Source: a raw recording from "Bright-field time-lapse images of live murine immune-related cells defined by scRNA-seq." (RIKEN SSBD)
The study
The depositors filmed single live mouse cells in bright field, then isolated each with an automated cell picker and profiled it by single-cell RNA sequencing, which gave its type. One set covers three cell lines (T cell, leukemia, hematopoietic progenitor); the other covers primary peripheral blood mononuclear cells (CD4+ T, CD8+ T and B cells).

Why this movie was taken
It is one of many recordings in a collection pairing live images with a sequencing-based cell type, and was not chosen for any event. It shows one primary mouse CD8+ T cell; any other cell in view is of unknown type. Greyscale transmitted light, Nikon Ti2-E, 20x objective, one focal plane; brightness is optical contrast and depends on focus, not a reporter. 30 frames, 1 min apart, 0 to 29 min. The field is 32 x 32 µm, enlarged 4x (0.08 µm per pixel as shown), with fixed contrast and no frames dropped or averaged. The crop appears re-centred on the cell in each frame (inferred), so travel across the dish cannot be read. No treatment or control is recorded; medium, temperature and substrate are unknown.

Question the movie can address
What do the cell's outline, size and internal texture look like over 29 min, and do they change?

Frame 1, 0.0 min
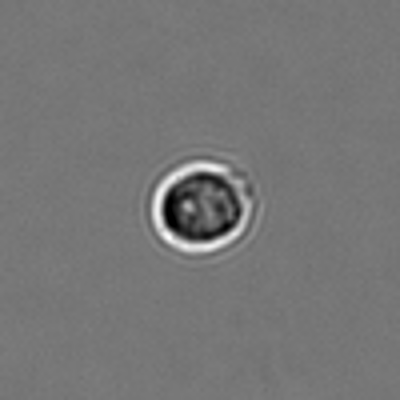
A resting CD8+ T cell is small and built for waiting: the nucleus fills most of its volume, with a thin shell of cytoplasm holding a few mitochondria and other organelles. Beneath the plasma membrane, a contractile actin-myosin cortex tends to round the cell, while local actin assembly can push out microvilli, ruffles or a leading edge. In other work, T cells polarise and crawl when given chemokine or adhesion cues, and enlarge over many hours after antigen activation. With no stimulus recorded here, the movie probes the cell's baseline over half an hour: whether it holds its shape, size and internal organisation.

The cell is now compact and nearly round, roughly 6–7 µm across, as expected for an unactivated mouse lymphocyte, and it has no leading edge or trailing uropod. Its continuous margin suggests an intact membrane, although bright field cannot prove viability. The mottled interior probably combines condensed chromatin with overlying organelles; focus also shapes this texture, so the brighter spot inside cannot be named. At one place a small irregular projection, about a micrometre in size, breaks the smooth outline. It could be a ruffle, a small bleb, or an attached vesicle or fragment; whether it changes shape or retracts will help separate these.

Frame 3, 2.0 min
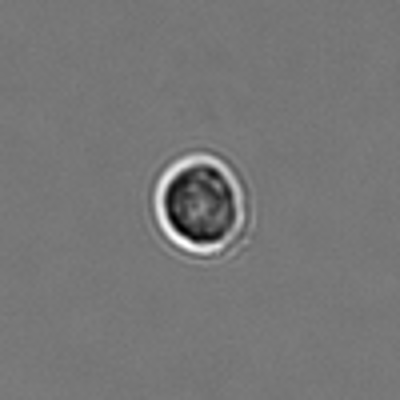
The T cell keeps its compact size but does not hold still: within two minutes its surface irregularity and its long axis both change orientation. The micrometre-sized projection leaves its original site by 1 min, when a small break appears in the margin on roughly the opposite side, and by 2 min only a faint irregularity remains at a third place. Either the cortex retracts one small protrusion and forms others, which local actin turnover can do in under a minute, or a weakly attached cell is rolling and carrying one persistent feature around.

The interior does not decide between these. The bright spot cannot be followed, and turning one minute's mottling in the image plane does not bring it into register with the next, so simple in-plane spinning is not supported. The slightly oval cell becomes rounder and then elongates along a different axis. Rolling over, organelle movement, cortical squeezing or a focus shift could each rearrange the texture, and one-minute sampling cannot separate them. No lasting leading edge or uropod forms, so the cell shows no sustained polarity. A fixed outgrowth at one surface site now looks less likely, unless the whole cell turned.

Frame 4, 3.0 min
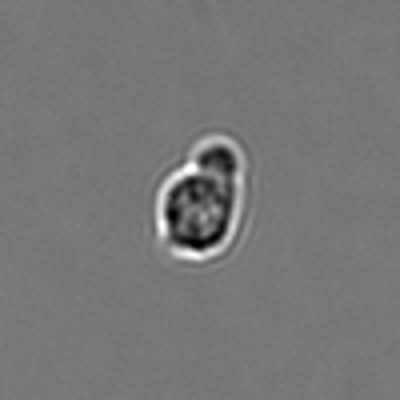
The T cell now breaks its round symmetry: within one minute it pushes out a broad, blunt lobe about 3 µm across, and its whole length grows from roughly 6 to nearly 9 µm. The lobe's outline runs smoothly into the body on one side and meets it at a sharp notch on the other, so cytoplasm has probably flowed out through a wide neck. The main body shortens slightly, as expected if volume is redistributed rather than gained. Its mottled, probably nucleus-filled interior stays behind, while the lobe looks more uniform.

Cortical contraction could drive this by squeezing cytoplasm through a weak patch as a bleb, or actin assembly could push out a pseudopod; this frame cannot separate them. A touching fragment is less likely given the continuous margin. The rim is also interrupted near the opposite end, perhaps by a small tail or membrane irregularity. Passive rolling alone no longer explains the changes. Whether the lobe persists will show if this is true polarisation.

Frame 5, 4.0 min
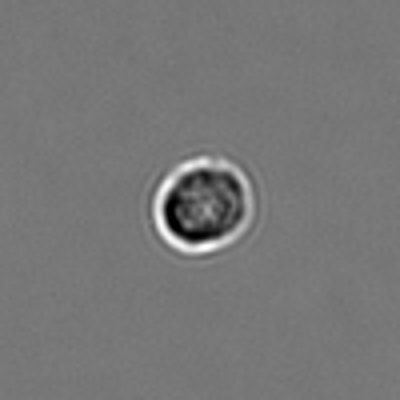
The T cell takes its lobe back within a minute and rounds up again, so the symmetry break at 3 min was a brief excursion, not stable polarisation. Along the former lobe axis it shortens from nearly 9 to just over 6 µm, while across that axis it widens from just over 5 to about 6 µm. The projected area falls by about a tenth, as it should when an elongated body rounds up at constant volume, so the lobe's cytoplasm probably flowed back instead of being shed. The lobe could instead have turned under the cell, but the wider body makes that less likely.

Retraction this fast fits a bleb, where actin and myosin reassemble beneath the bulging membrane and pull it in. In other work, killer T cells depleted of Arp3 made blebs about 3 µm across that grew in about 19 s and retracted in about 32 s, but control cells did not bleb (PMC7028084). A pseudopod that failed to gain adhesion could collapse as quickly, so the mechanism stays open. A small interruption in the rim near the former notch may be a remnant fold, and the gap at the opposite end has closed. Fine curved texture on the flank nearest the former lobe may be cytoplasm resettling beside the nucleus.

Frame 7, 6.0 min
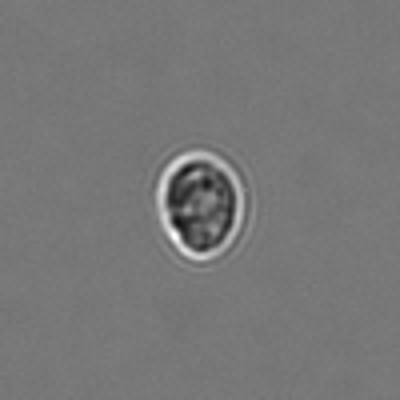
The T cell leaves its rounded state again, becoming an asymmetric ovoid that keeps its proportions while its long axis swings. By 5 min it tapers to a blunt tip where the rim is faint and interrupted, so a small, thin or out-of-focus protrusion probably sits there. By 6 min the tip is sealed and smooth, and the narrower pole lies about a quarter turn away. Both shapes measure roughly 7 by 5.5 µm, with little change in projected area from 4 min, so the cell redistributes volume rather than swelling.

The matching dimensions favour a tapered cell turning on weak adhesion. Cortical contraction that retracts one tip and extends another could give the same result, since the texture is too rearranged to track. A curved streak and dark spot now appear near the broader pole, perhaps a nuclear fold or organelles at a new focal level. Without a lasting front, this is still shape fluctuation rather than established migration polarity.

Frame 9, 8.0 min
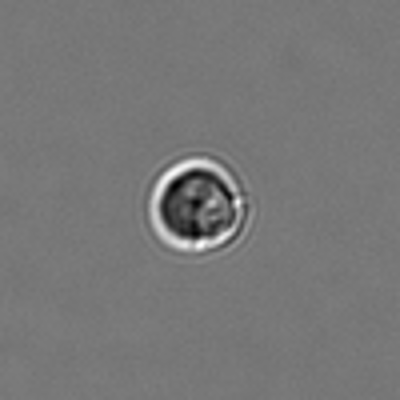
The T cell rounds up again, then begins to set one flank apart from the rest of its surface. By 7 min the tapered pole is gone and the outline is nearly circular, just under 6 µm across inside the rim. Projected area falls by roughly a tenth. An ovoid about 7 by 5.5 µm would make a sphere close to this diameter at unchanged volume, so cortical tension could explain the rounding without volume loss. An ovoid tilting toward end-on view could contribute.

By 8 min a flank about 4–5 µm wide has a thinner rim and a lighter, finely textured interior, and it meets the main body at a sharp notch on one side and a small rim break on the other. This resembles the 3 min lobe in a shallower form, so it is probably cytoplasm filling a low bulge, although a fold tilted out of focus could look similar. Repeated excursions and rounding make passive turning alone less likely.

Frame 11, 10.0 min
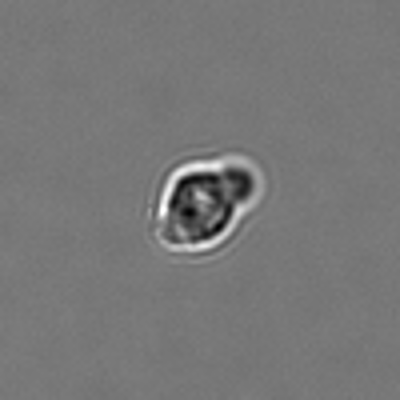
The T cell first withdraws its low bulge, then breaks symmetry at two opposite poles at once. At 9 min it is an almost perfect sphere in outline, about 6 µm across with an unbroken rim, as expected when cortical tension dominates. By 10 min it spans nearly 9 µm, about as long as at 3 min, with a rounded lobe about 2.5 µm wide joined through a constricted neck. At the opposite pole the cell forms a smaller, paler corner with a thin, interrupted rim.

The lobe is smooth and nearly textureless, so it is probably organelle-poor cytoplasm, while the nucleus likely stays in the mottled body. Its broader, softer rim suggests that it sits at another height. Pressure-driven blebbing through a cortical gap fits its round shape and neck. Yet protrusions at both poles could also be an emerging front and uropod, the head-to-tail layout of crawling T cells in other work. Only persistence along this axis would favour polarisation over another brief excursion.

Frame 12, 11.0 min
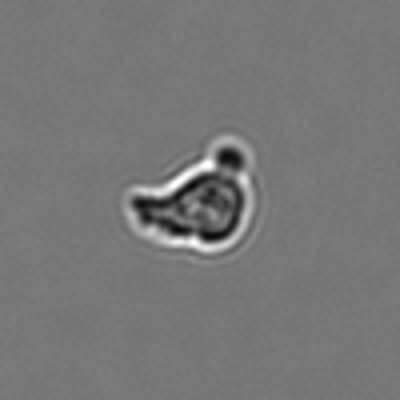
The T cell makes its strongest symmetry break so far, drawing one side into a tapered extension about 4 µm long while a rounded lobe remains elsewhere. The extension probably grew from the pale corner seen at 10 min, and carries the cell to about 9 µm long even without the lobe. Its uneven flank and knobbly tip look unlike a smooth bleb, so local actin assembly probably shapes it. The mottled, likely nucleus-filled region stays in the rounder body, beyond a notch that may mark a cortical constriction.

The lobe, if it is the same one, has tightened into a bead with a dark core about 2 µm across and only a faint neck, so it could be a shrinking bleb, a raised uropod-like knob or a part close to pinching off. Lobe and extension have shifted from opposite poles to roughly a right angle, so whole-cell turning in the image plane cannot explain the change. The cell is more polarised, but which end is front remains unclear.

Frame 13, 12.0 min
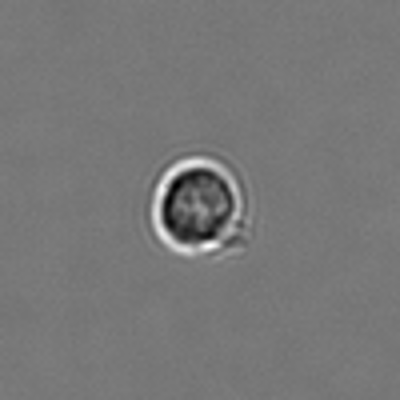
The T cell abandons its strongest polarisation within a minute, withdrawing both the tapered extension and the beaded lobe into a nearly spherical body about 5.6–6 µm across. Projected area falls by roughly a quarter, but a long, irregular cell can round up this way without losing volume. Cortical actomyosin tension probably pulled it in as the protrusions lost actin support or failed to hold adhesion. The spare membrane would then fold into microvilli or wrinkles too fine to resolve here. The bead was most likely reabsorbed: no free fragment lies nearby, though one could have drifted away or out of focus.

A faint, flat-looking structure about 2 µm wide remains on one flank, with two small dark spots and a displaced rim. It lies roughly opposite the former extension, so it is either a new thin ruffle or a remnant carried there as the cell turned. Polarity again fails to last, which weakens the emerging front-and-uropod reading.

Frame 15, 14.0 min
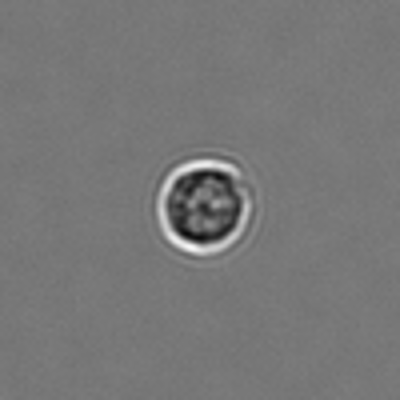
The T cell completes its rounding, then disturbs its surface at another site. By 13 min it has withdrawn the thin structure and become a nearly perfect sphere, about 6 µm across inside an unbroken rim, much as it was at 9 min. Returning to about the same diameter after such a large extension suggests that it kept its volume and lost no large piece, so reabsorption of the bead looks more likely. Cortical tension probably sets this shape whenever protrusions lack support.

By 14 min a gap under a micrometre wide interrupts the rim, with a shallow notch in the body beside it, roughly a quarter turn from the former structure. A small fold or starting protrusion could bend light this way; a torn membrane is unlikely while the cell keeps its size and strong contrast. The smooth outline at 13 min favours a newly formed irregularity, although a feature hidden above or below the cell could have turned back into view.

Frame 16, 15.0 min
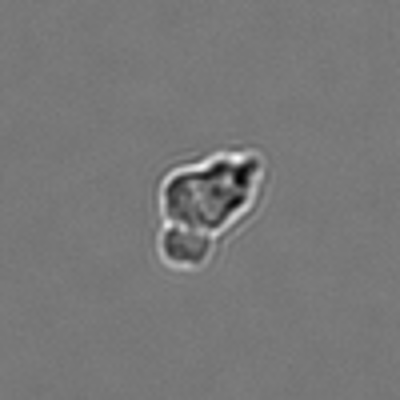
The T cell breaks out of its sphere at two ends at once, making its longest shape so far, about 10 µm from tip to lobe. One end tapers to a small, angular, dark tip on the side where the rim gap and notch lay at 14 min, so that irregularity may have been the protrusion's start. Roughly opposite, the cell pushes out a blunt, paler lobe about 3.5 by 2.5 µm.

The lobe meets the body at paired notches, with an interrupted bright band across the junction. This suggests a contracted ring of cortex, probably with cytoplasm still continuous through it. Projected area rises by perhaps a fifth, as unrounding can produce without growth. The smooth lobe suits pressure-driven cytoplasmic flow, while the angular tip suits local actin assembly or a gathered, folded tail. Repeating the two-ended layout of 10 min revives the front-and-uropod reading, but the earlier attempt collapsed by 12 min, so persistence remains the test.

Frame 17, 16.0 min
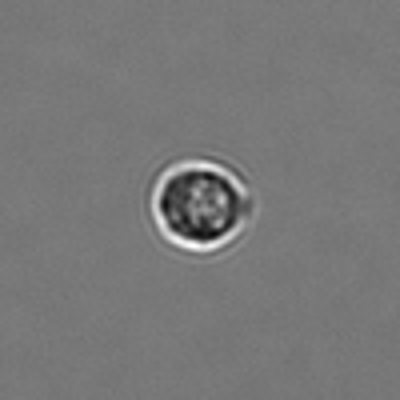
The T cell collapses its two-ended shape within a minute, so this polarisation is shorter-lived than the one at 10–11 min. Both the blunt lobe and the angular tip are gone, and the body is again nearly round, about 6 by 5.5 µm inside the rim. No separated fragment lies nearby and the cell regains its usual rounded size, so the lobe was most likely reabsorbed. That supports an open cytoplasmic neck rather than a pinching-off constriction.

Losing both ends together suggests that cortical tension rose or adhesion failed across the whole cell, rather than one protrusion simply shrinking. A pale stub about 1 µm wide still interrupts the rim, on roughly the side of the former tip. It may be that tip's last folded membrane, much like the remnant left at 12 min, or a new small protrusion. The cell can evidently assemble two unlike ends but does not stabilise them, which weakens the crawling interpretation.

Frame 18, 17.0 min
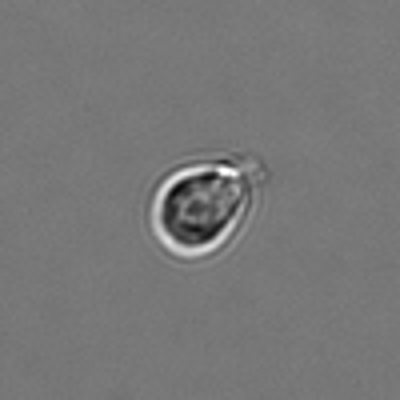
The T cell unrounds again within a minute, this time into a single-tipped teardrop. Its body narrows toward a point beside the 16 min stub, reaching roughly 7 by 5.5 µm inside the rim, while the opposite pole stays broad and smooth. A frayed, faint projection about 2 µm across extends beyond the tip. Its low contrast suggests thin membrane, such as a ruffle or clustered folds, rather than a cytoplasm-filled bleb, so local actin probably shapes it. The very bright patch at its base may be a steep fold or constricted cortex.

The paler tapered end holds small ring-like details, perhaps vesicles or other organelles, while the nucleus probably fills the broader end. Crawling T cells in other work carry organelles in a rear uropod behind the nucleus, so this could be a tail, but a ruffling front is also possible without a readable travel direction. The stub's nearby position suggests that one cortical site may survive rounding, so the 16 min collapse may not have erased polarity completely.

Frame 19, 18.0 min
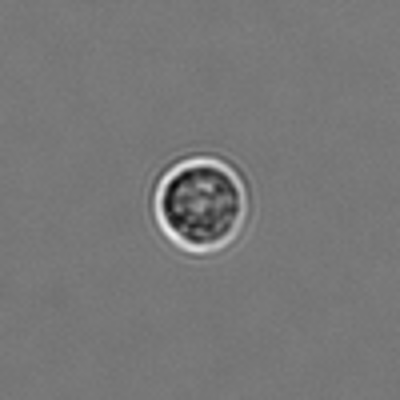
The T cell withdraws both its tapered end and the frayed projection within a minute, returning to an almost circular outline about 6 µm across inside a continuous rim. A 7 by 5.5 µm body would round up to about this diameter at unchanged volume, and the projected area hardly changes, so nothing suggests that the cell lost volume with its tip. Cortical actomyosin tension probably pulled the tip in once its actin support or adhesion failed, and the thin projection most likely folded back into the surface.

Unlike at 16 min, no stub marks the former tip, which weakens my suggestion that one cortical site survives rounding, although a small remnant could lie above or below the cell. The ring-like details are no longer gathered at one end, and mottling spreads across the interior, so the organelles have probably resettled around the nucleus, with cell turning or focus also possible. The cell repeatedly returns to nearly this rounded size, so its protrusions look reversible rather than like steps toward growth or stable crawling polarity.

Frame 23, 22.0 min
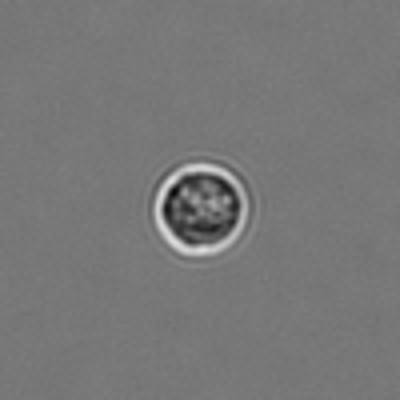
The T cell makes one more brief taper, then settles into its longest spell so far without a clear protrusion. At 19 min it narrows to a blunt tip with a faint, interrupted rim, measuring about 7 by 5.5 µm inside the rim. Pale streaks converge toward the tip, perhaps organelles or nuclear folds drawn along the taper.

By 20 min the tip is gone and the rim is sealed. The body is a mild oval with its long axis roughly a quarter turn away, so cortical tension probably pulled the tip in while the cell turned or relaxed. It reaches near-roundness by 21 min and is still about 6 µm across at 22 min, with no sign of growth.

Actin-driven protrusion may be weakening or adhesion failing, though three calm frames cannot show that the activity has ended. The mottling still rearranges every minute under the steady outline, so the cell is probably still turning or its organelles are moving. A curved band near one flank may mark the nuclear edge.

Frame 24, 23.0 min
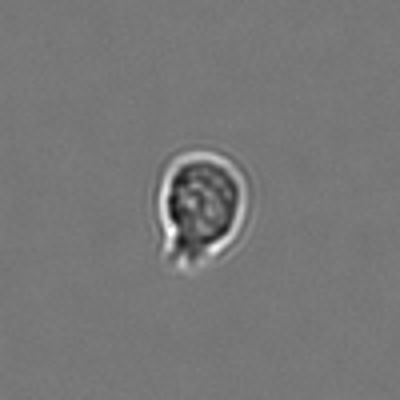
The T cell ends its calm spell, breaking symmetry at one end within a minute, so my suggestion at 22 min that protrusion might be weakening now looks wrong. The body narrows to about 5.5 µm inside the rim and lengthens to about 7 µm, as redistribution at constant volume would produce. One pole stays broad and smooth, while the other opens into a ragged end about 3 µm wide, where short streaks replace the rim.

This frayed end resembles the projection at 17 min more than the smooth lobes. It is probably thin membrane folded or ruffled by local actin assembly, though a gathered, uropod-like tail is also possible. A rupture is less likely while the body keeps its size and contrast. A slight notch and a very bright rim patch on one flank may mark contracted or steeply folded cortex. Curved bands fill the rounder body, perhaps nuclear folds or chromatin, suggesting that the nucleus stays behind the protruding end.

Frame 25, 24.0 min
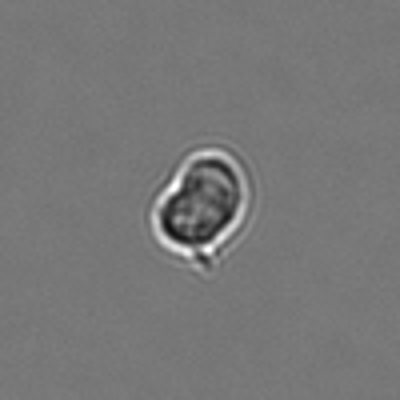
The T cell gathers its ragged end into a narrow stub without rounding up, so this time the body stays polarised for a second minute. The opening about 3 µm wide closes to a rim gap under 1 µm, and a dark stub roughly 1.5 µm long remains near the same pole. Local actin turnover probably folded the spread membrane together, much as a retracting ruffle or small tail would.

The body is still about 7 µm long inside the rim but now bends around a shallow indentation on one flank, with a rounded shoulder filling out on the stub side. The notch seen at 23 min may have shifted along the cell as cytoplasm flowed past it, or a new patch of cortex may have contracted. Mottling spans both sides, so the nucleus may be bent there. The smooth far pole shows a pale arc, perhaps the nuclear edge beneath cytoplasm. A front there with the stub trailing would suit crawling, but that remains a guess.

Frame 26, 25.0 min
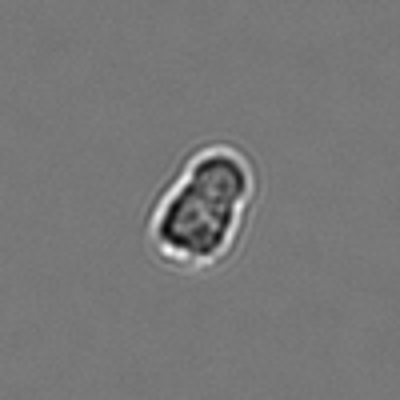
The T cell now carries its polarity into a third minute, longer than its earlier two-ended shapes, as the smooth pole swells into a rounded lobe about 4 µm wide. The body stretches from about 7 to just over 8 µm inside the rim and slims to about 5 µm, so volume is probably redistributed rather than gained. The single indentation at 24 min becomes paired notches, suggesting a constricted belt of cortex with cytoplasm flowing through it. Crawling lymphocytes in other work show similar constrictions. Division is unlikely, because this waist is shallow and off-centre.

At the opposite pole the dark stub has gone, leaving a flattened end with a broken, uneven rim, probably its folded membrane drawn in or gathered there. Mottling reaches into the lobe, so the nucleus may be deforming through the waist, though organelles could look similar. A smooth front and gathered tail now seem more plausible, but travel remains unreadable.

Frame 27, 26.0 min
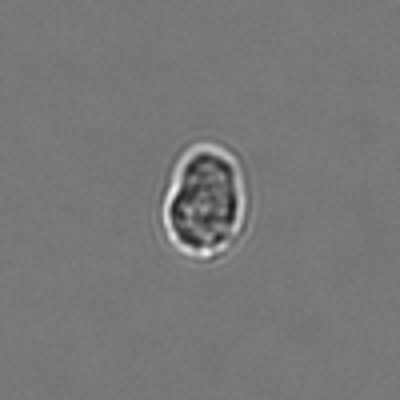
The T cell holds its polarity into a fourth minute while relaxing its waist, so it has neither divided nor collapsed into a sphere. The body shortens from just over 8 to about 7.5 µm inside the rim, still roughly 5 µm wide, and its axis swings by some 20 degrees. One of the paired notches is now nearly straight, leaving a shallow indentation on the opposite flank. The former lobe has merged into a tapered end about 4 µm wide.

The cortical belt has probably loosened, or the nucleus and cytoplasm have filled the constriction. Fine mottling now spans both halves, which suits either, though focus also affects it. The broader pole has rounded up, with only a small rim gap and bright spot where the uneven edge was, so its gathered membrane has probably been mostly drawn in. Losing that tail-like feature weakens the front-and-tail reading, even though the elongated shape lasts.

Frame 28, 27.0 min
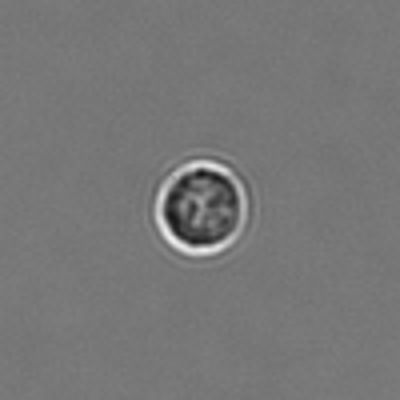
The T cell gives up its longest-lived polarity within a minute, becoming a nearly perfect sphere in outline, about 6 µm across inside the rim. A body 7.5 by 5 µm would round to about this diameter at unchanged volume, so the cell probably redistributed its contents without swelling or shedding a piece. Both the flank indentation and the tapered end are gone. Cortical tension has therefore probably become even around the cell, as front-to-rear differences in actin and myosin faded or adhesion failed.

The nucleus, if it was squeezed through the waist at 25 min, has probably rounded up as well: pale bands now branch between darker patches in the middle of the cell, perhaps nuclear folds or chromatin boundaries, although focus could create a similar pattern. Only a hairline mark crosses the otherwise continuous rim, so no clear remnant of either end persists. Four minutes of elongation did not commit the cell to stable polarity, further weakening the crawling interpretation.

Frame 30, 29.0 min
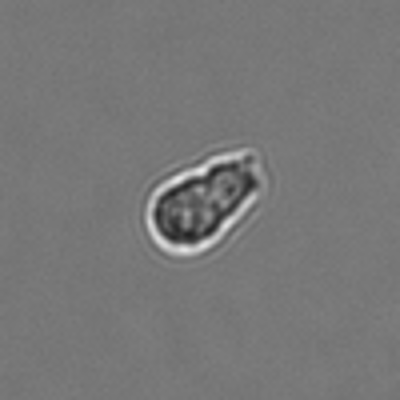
The T cell stays round for a second minute, then extends one side within the next, ending the movie polarised. At 28 min it is still about 6 µm across, but a small rim break and notch appear on the side that later protrudes. As at 14–15 min, a local patch of weakened cortex or new actin assembly may start the extension, though the cell could have turned in between.

By 29 min the cell is about 9 µm long inside the rim, with a body 5 µm wide and an extension roughly 3.5 µm wide beyond a one-sided notch. These dimensions fit constant volume. The extension's ragged tip suggests folded or ruffled membrane, and its ring-like texture suggests organelles, while the nucleus probably stays mainly in the broader body. Uropod and front remain possible.

Over 29 min the cell repeatedly changes outline and texture without clear net growth. Recurring polarity is not by itself evidence of crawling: in other work, T cells bound too weakly to migrate made rapid, tortuous shape changes without much movement, "running on the spot" (PMC2276041). That would fit here, but travel is unreadable, so crawling is not excluded.

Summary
A resting CD8+ T cell wraps a large nucleus in thin cytoplasm under a contractile actin-myosin cortex. Even cortical tension probably rounds the cell, while weakened cortex or local actin assembly pushes parts of it out. This cell switched repeatedly between the two states. It began nearly round and about 6 µm across, made a blunt lobe at 3 min that took its length to nearly 9 µm, withdrew it by 4 min, then tapered at 5–6 min. It became two-ended at 10–11 min and rounded by 12–13 min, then reached about 10 µm at 15 min and was nearly round again at 16 min. Brief tapers followed at 17 and 19 min, with a calm spell at 20–22 min. Its longest elongated spell ran from 23 to 26 min, with a waist at 25 min. It was round at 27–28 min and ended about 9 µm long. The protrusions were probably reabsorbed, since no shed fragment was seen and the round size kept returning. Cortex, actin and adhesion were not imaged, so the mechanism is inferred.

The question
The movie answers this partly. Outline clearly changes: the cell is compact with a small projection at 0 min, has a notched flank at 8 min, is two-ended at 15 min, frayed at one pole at 23 min and elongated at 29 min. Size shows no clear net trend, because rounded frames (9, 13, 18, 22 and 27–28 min) return to about 6 µm and almost the same projected area. Projected area rises by up to about a third in extended shapes, and one focal plane cannot measure volume. Internal texture stays mottled but rearranges: neighbouring minutes usually match no better than distant ones, even after turning the image, although some pattern survives from 24 to 25 min. Organelle movement, nuclear deformation, rolling and focus cannot be separated. Travel is unreadable. Of three other CD8+ cells in the collection, two also made and withdrew protrusions, while one stayed round for 29 min with only small rim irregularities and an equally changeable texture. Shape activity therefore varies between CD8+ cells, and texture change does not require it.

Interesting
1. The cell makes repeated, irregularly timed protrusions without recorded stimulation, returning to a similar round size. This could be an excitable cortex cycling between tension and protrusion, or failed adhesion; weakly bound T cells in other work change shape rapidly while "running on the spot" (PMC2276041). The repetition is certain, the cause is not. Film many cells every few seconds with an F-actin reporter, on ICAM-1 and on non-adhesive surfaces, with and without myosin or Arp2/3 inhibition.

2. Smooth lobes (3, 10 and 15 min) look different from ragged ends (17, 23 and 29 min). They may be blebs and actin-rich ruffles or uropods respectively; I am moderately sure of the difference, but less so of the identities. The lobes match the size, and their loss within a minute fits the speed, of blebs in Arp3-depleted killer T cells, but control cells in that study did not bleb (PMC7028084). Image membrane and F-actin together, with ERM proteins as a uropod marker, in an uncropped field to read travel direction.

3. Mottling spans the indented body at 24 min and the waist at 25 min, so the nucleus may squeeze through a cortical constriction. Confidence is low, because mottling also rearranges in a cell that stays round. A live DNA dye with a myosin reporter in fast 3D imaging would show whether the nucleus deforms there.

